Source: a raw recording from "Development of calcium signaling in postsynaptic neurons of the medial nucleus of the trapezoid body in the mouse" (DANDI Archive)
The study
The authors image calcium in neurons of the medial nucleus of the trapezoid body (MNTB), an auditory brainstem relay whose neurons are each driven by a giant glutamatergic synapse, the calyx of Held. Slices come from mice aged one day to three weeks, spanning hearing onset (about day 12), and receive transmitter receptor agonists or trains of electrical stimuli.

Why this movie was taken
It is one of many recordings collected to compare receptor-linked calcium signals across ages, and was not selected for what it shows. The slice is from a postnatal day 14 mouse (sex not recorded), with AMPA, an agonist of AMPA-type glutamate receptors, applied; times and doses are not stored. Left: widefield GCaMP fluorescence (brighter when calcium rises), not corrected for bleaching. Right: dF/F against the first 40 s, smoothed and roughly bleaching-corrected using the last 40 s; dark grey is no change, black -5.1%, white +15.4%. Motion is uncorrected: paired light and dark edges suggest tissue movement, and bands or uniform shifts may be optical. Every second raw frame is kept, about 6 s apart, from 0 to 594.9 s; pixels are binned 4x4. Scale is not recorded; the view may be rotated or mirrored.

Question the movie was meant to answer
Does calcium change in cells of this slice during the recording with AMPA, and if so when, where and for how long?

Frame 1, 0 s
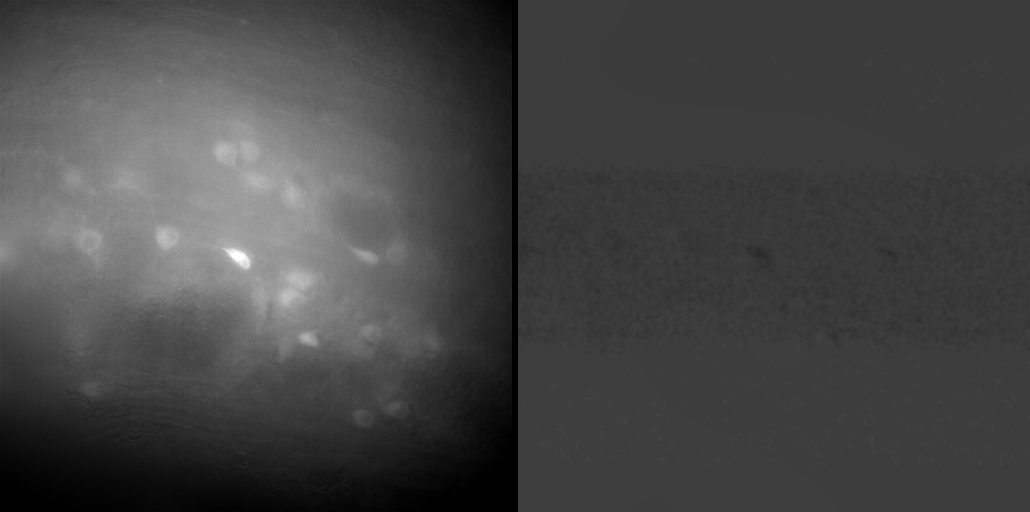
This slice holds part of the MNTB of a two-week-old mouse, a relay whose principal neurons each take their main excitation from one calyx of Held wrapped around the soma. In life, glutamate from the calyx opens AMPA receptors, the neuron fires with great timing precision, and its glycinergic output inhibits other auditory brainstem nuclei. In other work, synaptic AMPA receptors here switch around hearing onset from slow GluA1 to fast GluA4 types with little GluA2, so they stay calcium-permeable, while NMDA receptors decline (PMC6961283). Bath AMPA bypasses the calyx: calcium could enter through these receptors or through voltage-gated channels opened by depolarisation, so the recording tests how large that response is at this age.

About twenty GCaMP-expressing somata stand out from hazy neuropil and out-of-focus fluorescence. Several are rounded, as principal neurons are, and some have a dim centre, consistent with GCaMP excluded from the nucleus. One compact, elongated cell is far brighter; it may express more indicator or hold high calcium, perhaps because it is damaged, and brightness alone cannot say which.

The cells appear to be at rest: dF/F is near zero, with no soma rising above baseline. The straight-edged, slightly darker band crosses cells and neuropil alike, so it is optical, not a calcium drop.

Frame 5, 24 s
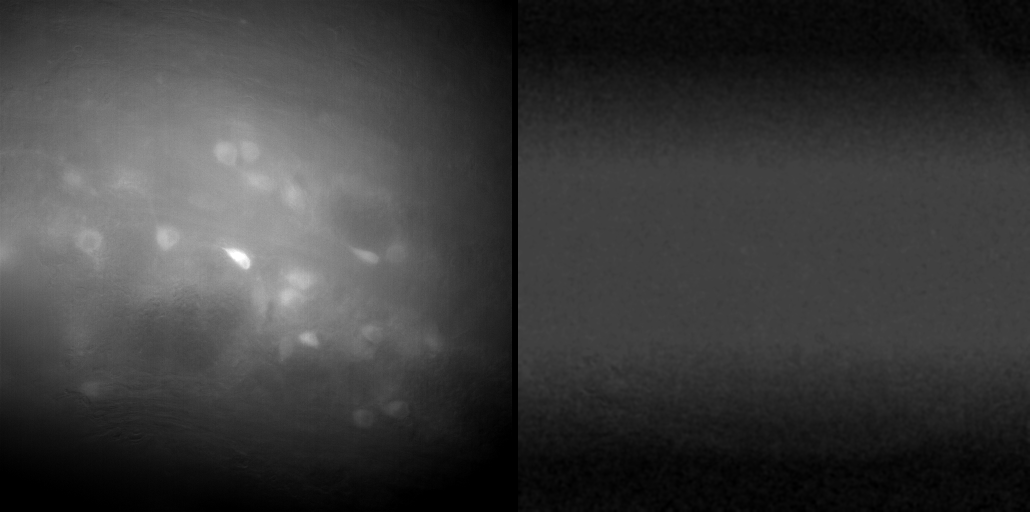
The neurons stay at rest through these 24 s: no soma brightens, and none stands out from the surrounding neuropil in dF/F. The brightest elongated cell begins very slightly below baseline and merges with its surroundings by about 12 s. That change is too small, and too easily produced by slight movement or focus settling, to count as a calcium rise.

This quiet is plausible for principal neurons in a slice, where the calyces have lost their cochlear drive. In other work, low-threshold potassium currents also help keep these cells from firing repetitively. Samples 6 s apart could miss brief transients, however, and dF/F against this same period cannot reveal steadily high calcium.

The abrupt darkening at 24 s spans the field in two horizontal bands, regardless of cell borders, so it is optical and not a calcium fall. Nothing yet indicates that AMPA has reached the cells.

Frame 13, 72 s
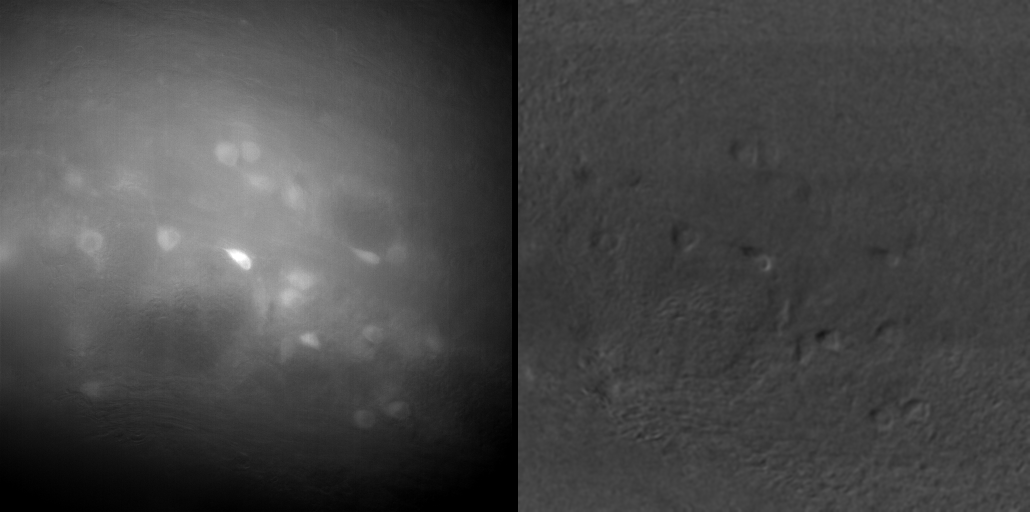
The MNTB somata still show no convincing shared calcium rise, but the slice has begun to move. From about 42 s, many cells and the fibrous neuropil gain a dark edge on one side and a light edge on the opposite side. These pairs strengthen through 72 s with the same orientation, so the tissue is drifting slowly. A calcium rise should instead brighten a whole soma. The drift could come from slice relaxation, perfusion flow or a solution change, so it does not date AMPA's arrival.

The smaller elongated cell is a possible exception: its body is faintly brighter, by about 0.5 to 0.8% over its surroundings, from 36 to about 60 s, without a clear dark partner at first. It then fades and has a dark-and-light edge pair by 72 s. The brightening survives when the cell's own displacement is followed, so a brief, spontaneous calcium rise in one cell is plausible, but a small focus shift fits as well. Its neighbours did not join in, as might be expected if AMPA had reached them all.

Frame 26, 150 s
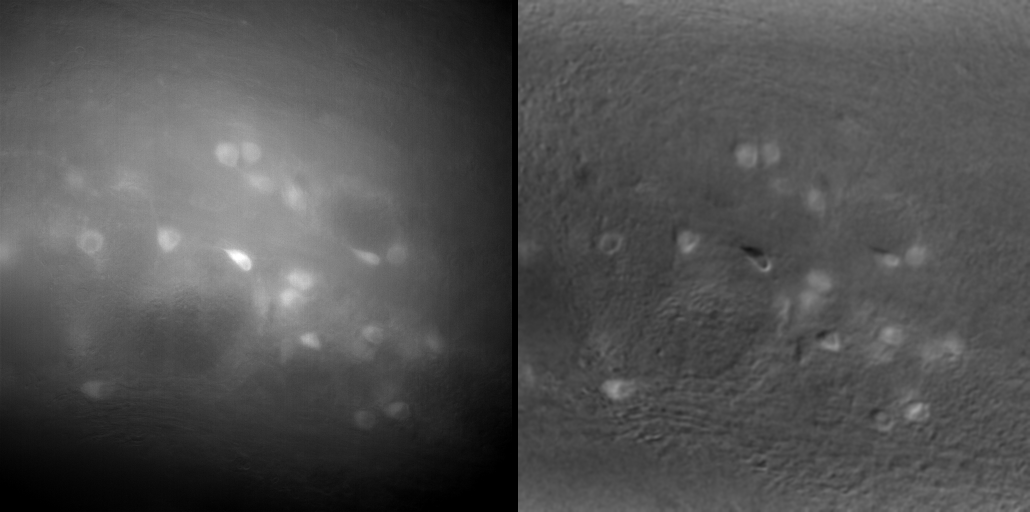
Calcium now rises together in many of the MNTB somata, the first shared response in this recording. Nothing has risen at 138 s; the close pair, the upper cell of the central cluster and a few lower cells lead at 144 s, and by 150 s about a dozen scattered cells are brighter across the whole soma by roughly 1 to 3% over their surroundings, unlike the one-sided edges of tissue drift. The ring-shaped cell brightens around a dim centre, as expected if GCaMP is excluded from its nucleus. One of the two small somata at the lower margin flashes at 144 s and has nearly fallen back at 150 s, so its first rise may be a brief burst of entry, perhaps from firing.

AMPA has probably reached the slice: principal neurons make few excitatory connections with one another, so a common agonist explains the near-synchrony better than local spread. Calcium could enter through calcium-permeable AMPA receptors, voltage-gated channels opened by depolarisation, or both; this movie cannot separate them. Unequal responses could reflect depth, drug access, indicator level or receptor number.

The smaller elongated cell brightens earlier, from about 96 s, and stays raised, perhaps an independent calcium rise, although drift contributes to its dark edge. The brightest cell shows only movement edges, with no clear rise.

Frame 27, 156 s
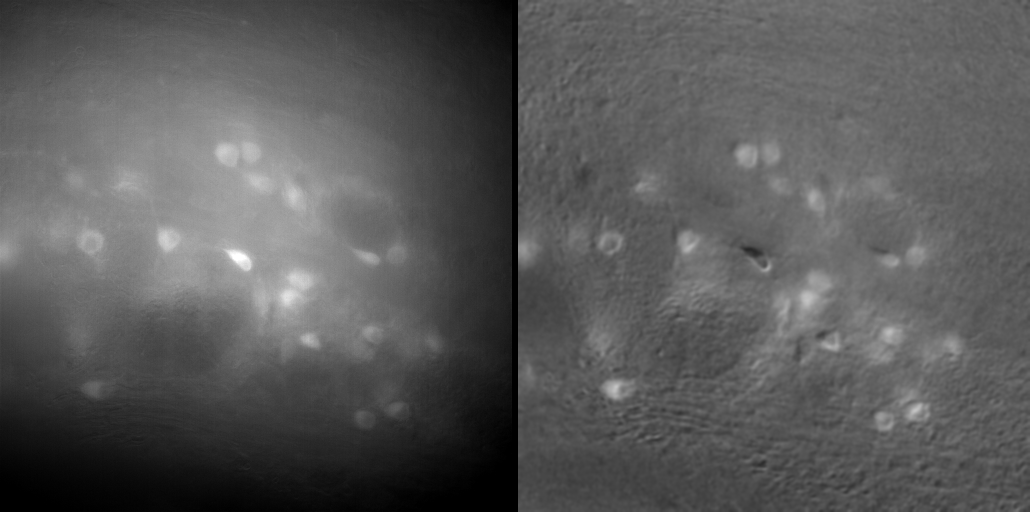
The calcium response is still recruiting cells: within 6 s, somata that had been silent or weak join those already raised. A blurred cell between the ring-shaped neuron and the close pair goes from almost nothing to a clear rise, as do a soma at the edge of the field beyond the ring-shaped cell and hazy patches near several somata. The ring-shaped cell and its counterpart among the lower cells brighten around their dim centres, while the close pair changes little and may be nearing a plateau.

Several late joiners are out of focus, so they may lie deeper, where AMPA arrives later by diffusion; differences in receptor number or potassium currents could also stagger onset. No clear front crosses the slice. The haze could be deeper somata, dendrites or neuropil, but the patch below the triangular soma has a straight side and may be partly optical. The brightest cell still shows only movement edges.

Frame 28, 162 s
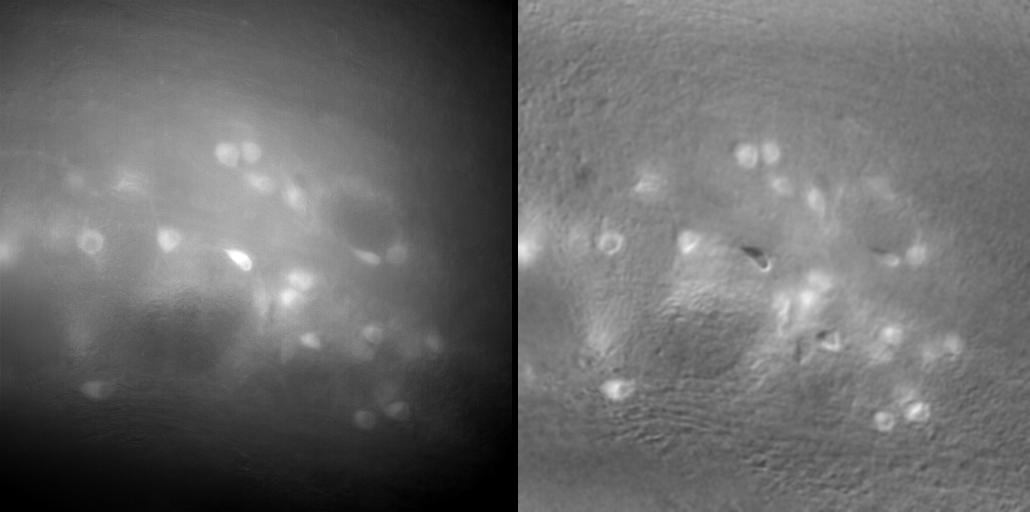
The calcium response is still building, but now mainly in the late, blurred parts of the MNTB rather than in the sharp somata. The out-of-focus soma at the field edge beyond the ring-shaped neuron brightens further, and haze spreads around it. The diffuse patches above the lower edge-side cell and below the triangular soma also strengthen. This fits AMPA reaching deeper cells, whose scattered light blurs together, though calcium in dendrites or glia could contribute.

The whole field becomes lighter in the same 6 s, by about 3% among the cells and 2% at the margins. Scattered light and perhaps a small optical change could explain the part common to both, but the excess among the cells points to calcium rising in structures too deep or fine to resolve. Above that shared haze, the ring-shaped neuron and several other early responders change little, which suggests their calcium entry is coming closer to balance with buffering and extrusion. The dimmer member of the close pair nearly catches up with its partner, so the earlier hint of a plateau was premature for that cell. The brightest cell gains less than the haze around it, so it shows no clear rise of its own.

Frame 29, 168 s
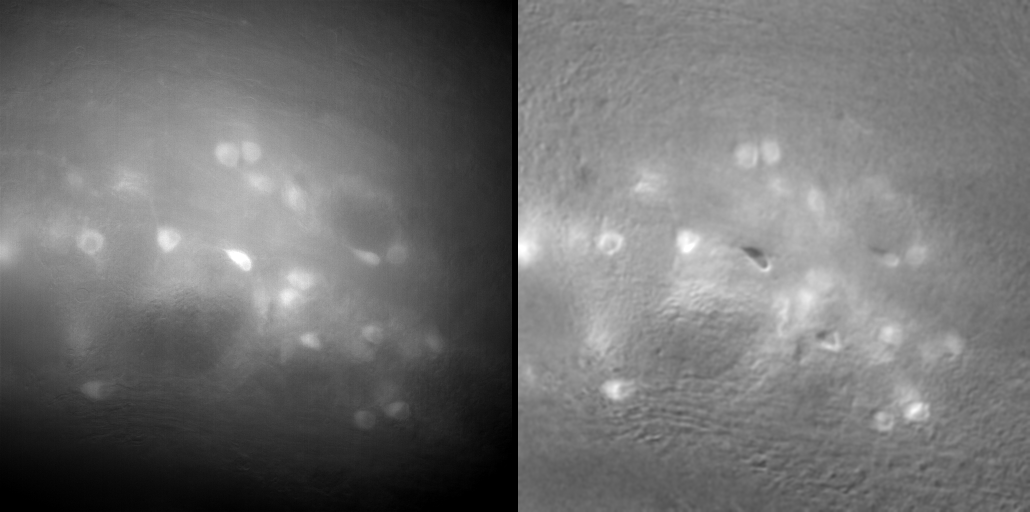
The calcium response is now splitting: some early-responding somata are starting to lose calcium while others are still gaining it. The close pair, the two blurred cells beside it and the sharp central cluster stand out less from their surroundings than 6 s ago. The background lightens over the same interval, and added haze should lift cells and surroundings alike, so cells that fail to rise with it have probably dropped.

The triangular soma and the out-of-focus soma at the field edge brighten further, and haze spreads from the latter toward the ring-shaped neuron, which itself holds steady. This fits later AMPA arrival or slower clearance there.

The decline probably means that extrusion and buffering are overtaking entry, as AMPA receptors desensitise or calcium channels inactivate; agonist washout is also possible. The lightening is now confined largely to the cell-rich middle, which gains nearly 2% while the margins scarcely change, so deeper cells and unresolved dendrites, not a field-wide optical shift, are its likely source. One 6 s step makes the somatic decline tentative.

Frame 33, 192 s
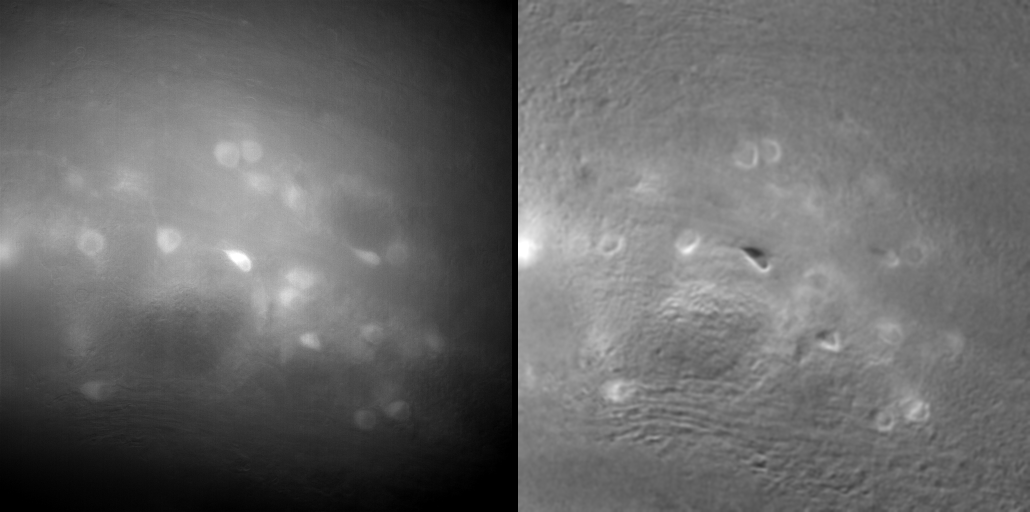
Calcium is now falling in most of the responding MNTB somata, supporting the tentative decline at 168 s. The close pair, the blurred cells beside it and the central cluster fade fastest and by 192 s barely exceed their surroundings. The triangular soma follows, and it and the ring-shaped neuron keep about a third of their peak excess; two lower cells keep more than half. The diffuse signal between the somata is later and slower: it peaks at 174 to 180 s and about three quarters remains, so calcium in unresolved dendrites or deeper cells probably outlasts that in the sharp somata. The out-of-focus soma at the field edge stays strongly raised. Pumps, exchangers and buffers are probably overtaking entry, through receptor desensitisation, channel inactivation or washout; the frames cannot say which.

The somata are also swelling. From about 174 to 180 s the close pair, the triangular and ring-shaped somata and the round cell beside the smaller elongated one expand, reaching about 8 to 10% greater radius by 192 s while their edges stay as sharp as before the response. Thin bright rims around the fading interiors mark this growth rather than calcium at the membrane. AMPA-driven sodium entry, followed by chloride and water, would explain it; in other slices NMDA or domoic acid also swells neurons (PMC8536653). A focus change could add a little.

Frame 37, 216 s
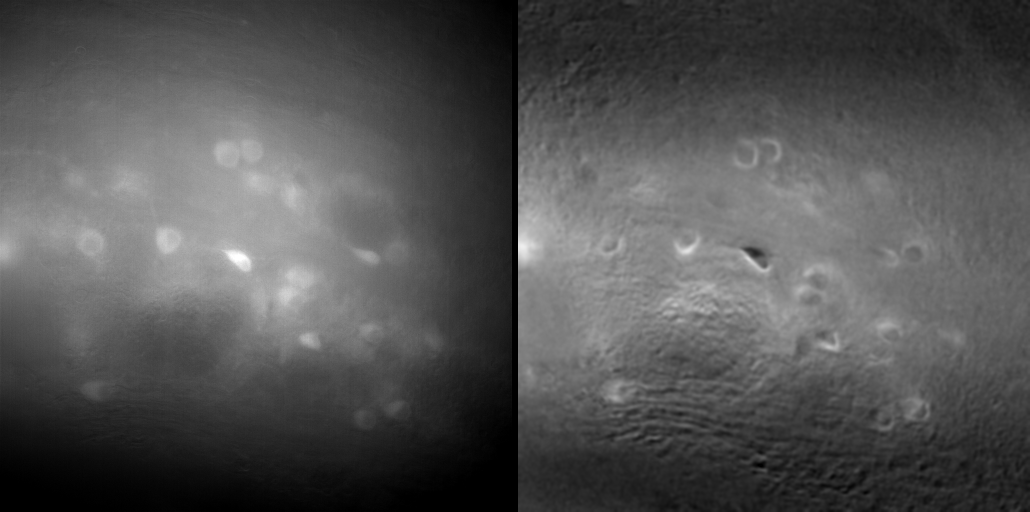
Calcium keeps falling in the responding MNTB somata, but much more slowly than just after the peak. The triangular soma loses most of its interior signal, leaving a crescent along its lower side, and the ring-shaped neuron and central cluster have nearly neutral centres inside thin rims. The out-of-focus soma at the field edge remains the most strongly raised, yet it and its surrounding haze are now shrinking too, so its response is prolonged rather than permanent. Slow extrusion against a small remaining entry could explain this tail, as could calcium returning from mitochondria; the frames cannot tell these apart.

The somata go on swelling as calcium falls: the close pair, triangular, ring-shaped and round cells now have radii about 10 to 20% above their resting size. The rims therefore reflect shape more than calcium. Once drift is allowed for, one of the close pair has a rim all the way round, which displacement alone would not give; drift still makes some rims brighter on one side. Volume that keeps growing after the calcium peak suggests that ions and water are still entering, or that volume recovery has not begun.

The darkening at 216 s crosses cells and neuropil in broad bands, so it is optical and not a calcium fall.

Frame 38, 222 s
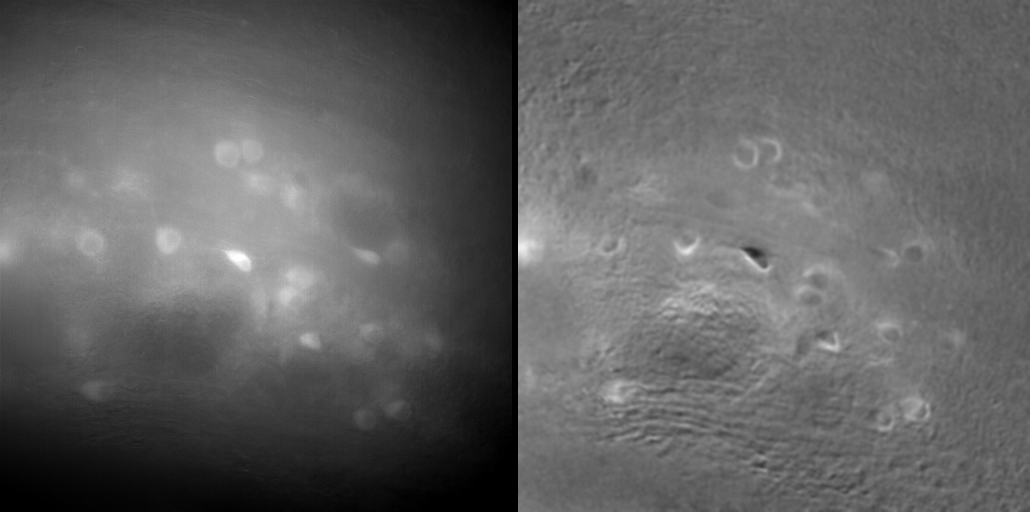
The MNTB somata hold almost the same calcium signal as 6 s ago, so the response remains in its slow tail with no second rise. The triangular soma keeps only its lower crescent, the close pair and ring-shaped neuron keep nearly neutral interiors inside their rims, and the out-of-focus soma at the field edge is still clearly raised. The swollen somata have not begun to shrink. The lower edge-side cell also keeps signal across its body, though its surroundings carry strong movement texture, so how much of that is calcium is uncertain.

The broad dark bands of 216 s have gone within one sample while the cells kept their contrast and the middle of the field stayed constant, which confirms that the bands were optical. Entry and extrusion are probably close to balance in the cells still raised, with any further decline too slow to resolve in 6 s.

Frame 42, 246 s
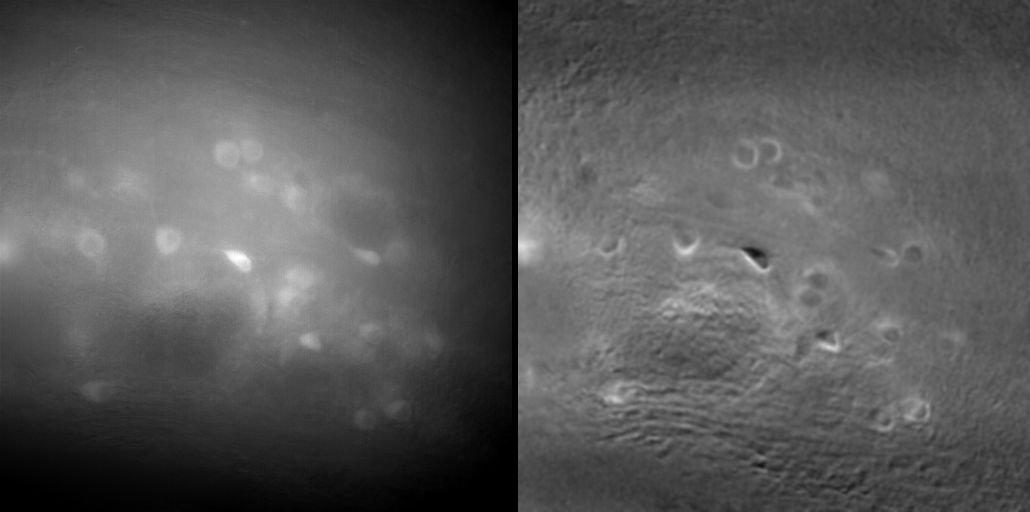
Most responding MNTB somata have finished their main calcium decline, and over these 24 s they lose only a little more. The triangular soma keeps its lower crescent and the close pair its rims, with no second rise in any cell. The diffuse signal among the cells is still about half its peak and falling slowly. The out-of-focus soma at the field edge is still the most strongly raised and fades only slightly, while the lower edge-side cell barely changes. Calcium clearance in these two is therefore far slower than the first fall elsewhere, or some entry continues.

Several somata, including the central cluster and a rounded cell below it, now have interiors slightly darker than their surroundings. Swelling offers a simpler reason than calcium falling below its starting level: the close pair, triangular, ring-shaped and round cells are now about 11 to 24% wider than at rest, so GCaMP is spread through more cytoplasm, and the dim, probably nuclear centres show more clearly. Uneven bleaching or a focus change could add to it. The broad dark bands near the field margins at 246 s cross cells and neuropil alike, so they are optical.

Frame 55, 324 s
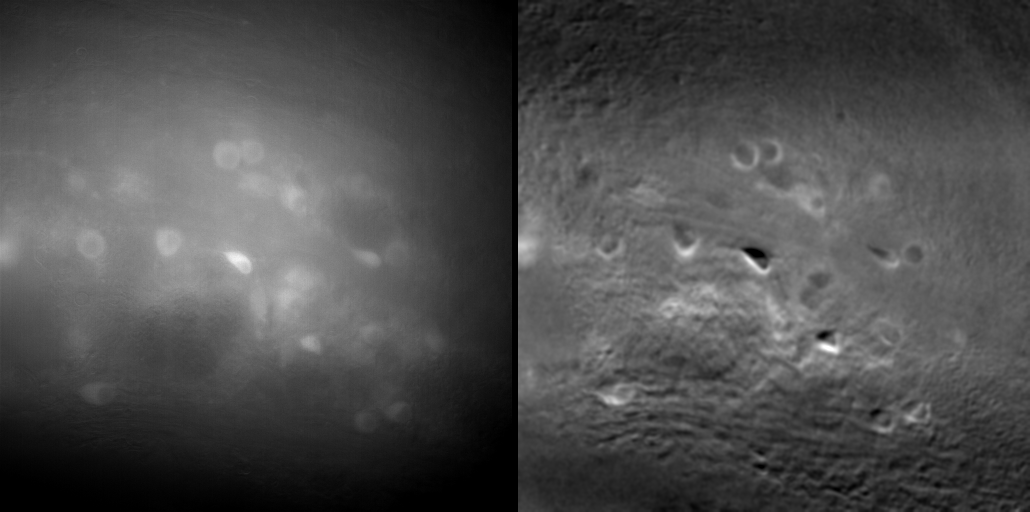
The MNTB somata show no second shared calcium rise over these 78 s; most stay near or slightly below their starting signal while they keep swelling and the tissue slowly moves. The close pair, triangular, ring-shaped and round cells reach radii about 17 to 27% above rest, so water has not been cleared although calcium fell minutes ago. The close pair and triangular soma develop darker interiors but keep a crescent on the same lower side, which fits dilution of GCaMP in a larger soma plus displacement. The brightest cell and the compact lower soma gain stronger dark-and-light edge pairs, which fits continued drift.

The central cluster loses most of its rim and becomes dark as its cells blur, so a focus change adds to the dip below baseline noted at 246 s. Calcium may have undershot as pumps outlasted entry, but this movie gives little support for it.

The out-of-focus soma at the field edge is still raised, though a little less, so its clearance is slow or some entry persists. The lower edge-side cell's signal narrows toward a crescent along its lower side, which weakens my reading of prolonged calcium there. The patchy brightening beside the brightest cell is textured and edged, so it probably reflects movement too.

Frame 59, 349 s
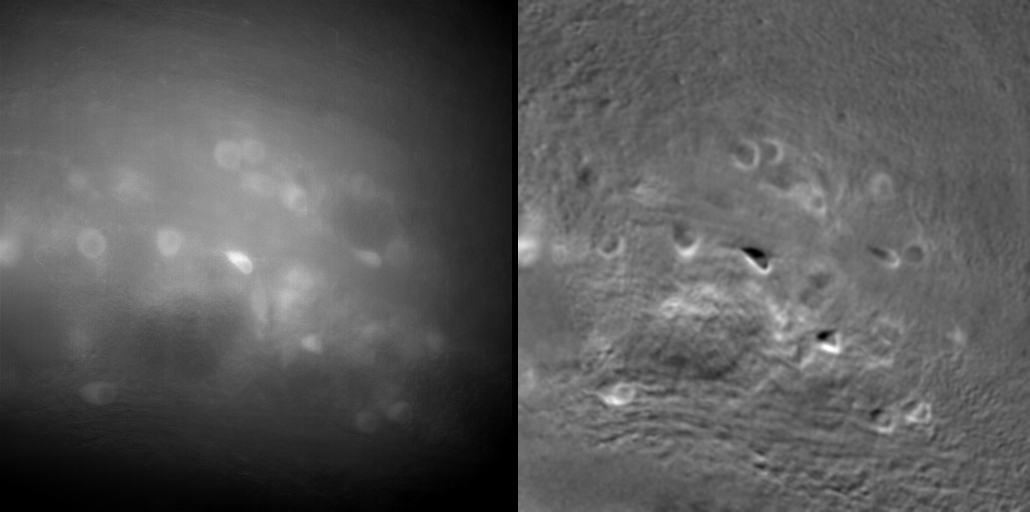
The MNTB somata remain in late recovery, still swollen, with no second shared calcium rise over these 25 s. What changes is mainly the tissue's position. The bright crescents of the close pair and the edge pair of the compact lower soma turn partly toward one side, as expected if the drift changes direction, whereas a calcium signal filling the soma should not turn this way.

The central cluster and the round cell beside the smaller elongated one become less dark, but their surroundings brighten by nearly as much and their contrast hardly changes. A small field-wide lift, probably optical, explains this better than calcium recovering from an undershoot.

The out-of-focus soma at the field edge stays raised, and a faint patch between it and the ring-shaped cell becomes slightly clearer. Slow clearance or small residual entry could sustain the soma's signal; the patch is too weak to call a new response. The darkening of the margins at 343 s spares the middle of the field, reverses by 349 s and spans cells and neuropil, so it is optical.

